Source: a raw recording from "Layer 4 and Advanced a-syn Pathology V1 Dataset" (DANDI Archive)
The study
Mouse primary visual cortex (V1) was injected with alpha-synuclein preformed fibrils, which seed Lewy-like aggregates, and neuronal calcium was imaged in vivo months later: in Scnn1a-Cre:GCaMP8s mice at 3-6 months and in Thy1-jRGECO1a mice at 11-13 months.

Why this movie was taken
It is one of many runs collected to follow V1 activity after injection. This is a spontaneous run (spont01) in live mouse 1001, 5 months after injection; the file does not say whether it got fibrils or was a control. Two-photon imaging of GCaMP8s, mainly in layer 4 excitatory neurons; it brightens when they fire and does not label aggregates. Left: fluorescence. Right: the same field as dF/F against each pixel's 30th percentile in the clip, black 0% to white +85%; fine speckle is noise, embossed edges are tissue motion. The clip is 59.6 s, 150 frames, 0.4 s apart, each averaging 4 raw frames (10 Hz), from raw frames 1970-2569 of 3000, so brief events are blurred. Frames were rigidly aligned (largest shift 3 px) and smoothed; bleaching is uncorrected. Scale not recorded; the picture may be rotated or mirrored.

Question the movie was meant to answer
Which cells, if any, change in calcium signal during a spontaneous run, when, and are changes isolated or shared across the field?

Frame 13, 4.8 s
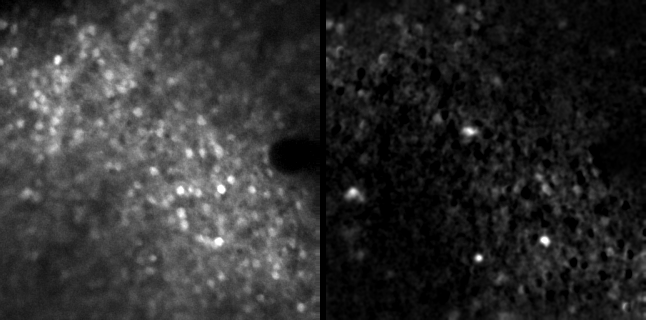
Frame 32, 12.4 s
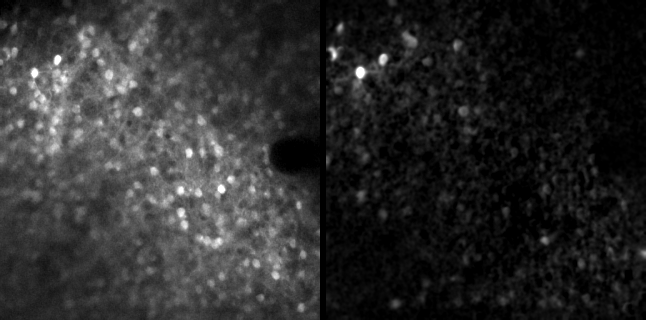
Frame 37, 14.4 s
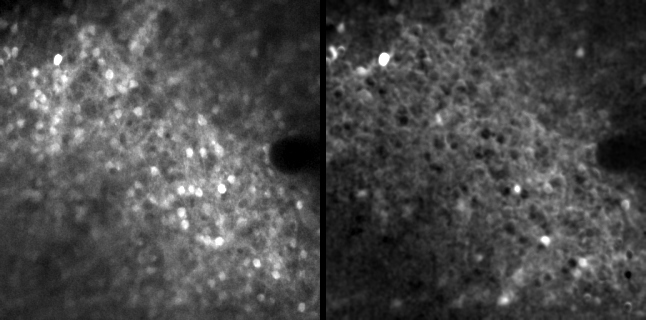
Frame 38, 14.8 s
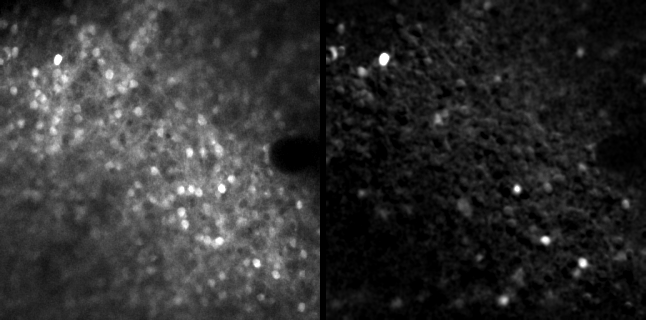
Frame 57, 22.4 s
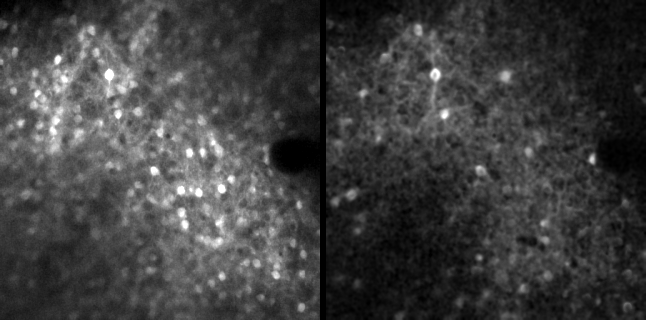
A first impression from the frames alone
Dominant firing passes between immediately adjacent neurons over tens of seconds. Seen: the 'lower-band soma' of the early notes and the 'lower-band soma' of 34.4-40.0 s lie at different positions, about one cell spacing apart. The first is active at 4.8, 8.4, 10.0, 11.6, 14.4-20.4 s and weakly to 23.6 s, then is not clearly active again. Its neighbour, the lower cell of the touching pair, lights at 27.2 s and recurs at 28.8, 30.4 and 34-40.8 s. A third neighbour is visible at 22.4-25.2 s and again, weakly, at 45.2-47.6 s. The nearby bright mid-band neuron keeps its position, so misregistration does not explain the switch. Inference: slow rotation of activity within a local cluster could reflect competition through shared inhibition, adaptation or changing input. A slow focal drift that trades one cell for another at a slightly different depth is the main alternative.

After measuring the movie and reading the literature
Two neighbouring neurons bright one after another
In a mouse's visual cortex one nerve cell stayed bright for about 19 seconds and, about 4 seconds after it faded, a close neighbour was bright on and off for 13 seconds; this happened once, and neither this clip nor three others shows that neighbours take turns more often than distant cells.

First, what cannot be shown. Alternation needs repeats, and this excerpt (600 of 3000 raw frames) holds one switch in one pair. The full run is not available, and neither of the two other mouse-1001 fields matches. The near-pair test has too little power in this clip once bleaching is corrected: 6 near pairs, and a 50% implant is missed.

The switch itself is seen. Cell E carries high calcium from 4.0 to 22.8 s, with a dip near 14 s, then rests. P2, 11 px away, is near rest for most of that time, rises within a frame or two at 27.2 s and recurs until 40 s. Window means are 0.54, 0.02, -0.01 for E and 0.03, 0.40, 0.00 for P2. Both are mildly raised together at about 1-3.6 s.

Processing does not make it. Motion is half a pixel or less, 46 quiet somata keep their contrast, outlines persist, and 0.4 s averaging cannot create epochs of 10 s or more, although it hides brief spikes. Clipping limits amplitude. Excerpting could, however, make a chance order look like a rule.

A rotation through the cluster is not supported. Only two of the four named cells succeed each other cleanly: T is active during E's plateau, and P1 fires with P2 and weakly during E. About 4 s pass between E's fall and P2's rise, so P2 did not switch E off.

Whether E and P2 oppose each other beyond chance depends on method. Uncorrected, circular shifts give p 0.28 and 0.30; detrended or bleach-corrected they give p 0.04 and 0.027, for a pair chosen after viewing. E is exclusive with only 2 of 50 cells (7 of 31 bleach-corrected), and P2 is one of them: evidence against my reading. On the other side, P2 is exclusive with 35 of 50 (22 of 31) because it fires late, and its closest partner is 124 px away. Fewer cells are active late in the clip; the fall is 42 to 6 uncorrected but 19 to 7 of 32 sustained cells once bleaching is removed.

Elsewhere, neighbours are not more exclusive than distant cells in 0 of 3 testable movies counted as positive: 35/89, 41/109 and 22/54 near pairs, all at or below the far rates. Implants show that the test would see an effect in about 20-30% of the remaining near pairs, not a rarer one.

My reading, inferred at about 0.75: neighbouring cells with separate slow epochs or in different scattered groups. Local competition stays possible (0.12). Slow, opposed spontaneous firing is known in isolated cortex; no source paper was found.

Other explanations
1. Independent long epochs, P about 0.45, and 2. different dispersed groups or a state or input change, P about 0.3 (together the best explanation). For 2: P1, P2 and the mid-band neuron light near 27.2 s and a cell 124 px off follows P2; active cells per 10 s go 19, 17, 16, 9, 10, 7 of 32 after bleach correction, from 42 to 6 without it. Against 2: no behaviour or stimulus record.
3. Local competition by inhibition or adaptation, P about 0.12. For: the E-P2 figures listed first under the best explanation. Against: about 4 s separates E's fall and P2's rise, so P2 did not end E; T overlaps E; P1 fires with P2 and weakly with E; no enrichment among near pairs in three movies. Weak or rare competition is not excluded: the test sees it only if about 20-30% of the remaining near pairs were exclusive.
4. Depth drift exchanging cells, P about 0.03. Against: quiet somata, outlines, fast onsets.
5. Lateral misregistration, P below 0.02: residual 0.5 px against 11 px spacing; realigned E and P2 traces r 0.997-0.998.
6. Alpha-synuclein effect: cannot be judged; treatment unknown, aggregates unlabelled.

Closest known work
Nearest opened: PMC5766587 (passages), isolated mouse S1 on electrode arrays; spontaneous firing fluctuates up to tens of seconds, with two anti-correlated networks at slow timescales. Same: slow, opposed spontaneous activity. Differs: in vitro, networks split by layer, 149 neurons in the example, not one adjacent pair. Left as new: only one example in vivo in V1, of a single switch.
PMC8643497 (passages): striatal PFF, layer 2/3 S1, awake; more spontaneous activity, stationary pairwise correlations unchanged, higher during whisking. Same: PFF model, two-photon, circular-shift control. Differs: area, layer; no handover in the passages read.
PMC10774145 (abstract and methods passages): V1 photostimulation activates similarly tuned cells nearer than 30 um and suppresses cells beyond. Same: local V1 interactions. Differs: stimulated, layer 2/3.
PMC8376248 (abstract only, not opened): V1 ensembles over weeks; different timescale.

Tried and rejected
- Gaussian local background gave E-P2 r -0.53, p 0.02; that background includes the neighbour and can create anticorrelation, so annulus traces were preferred. But bleach-corrected annulus traces give a similar value (r -0.52, p 0.027), so this background error does not explain it all.
- Near-pair median r in three other movies was -0.09 to -0.13 by the first method and 0.11, 0.02, 0.12 by annulus.
- The near-pair test in this clip: 11 of 25 near pairs exclusive, p 0.46, but after bleach correction only 6 near pairs remain (2 exclusive, p 0.91) and even a 50% implant is missed. Not usable as evidence here.
- E-W r -0.69, p 0.007: W is weak, late and picked after viewing; still a measurement against pure independence.
- The p value for other3 in a check is meaningless (no near pairs).

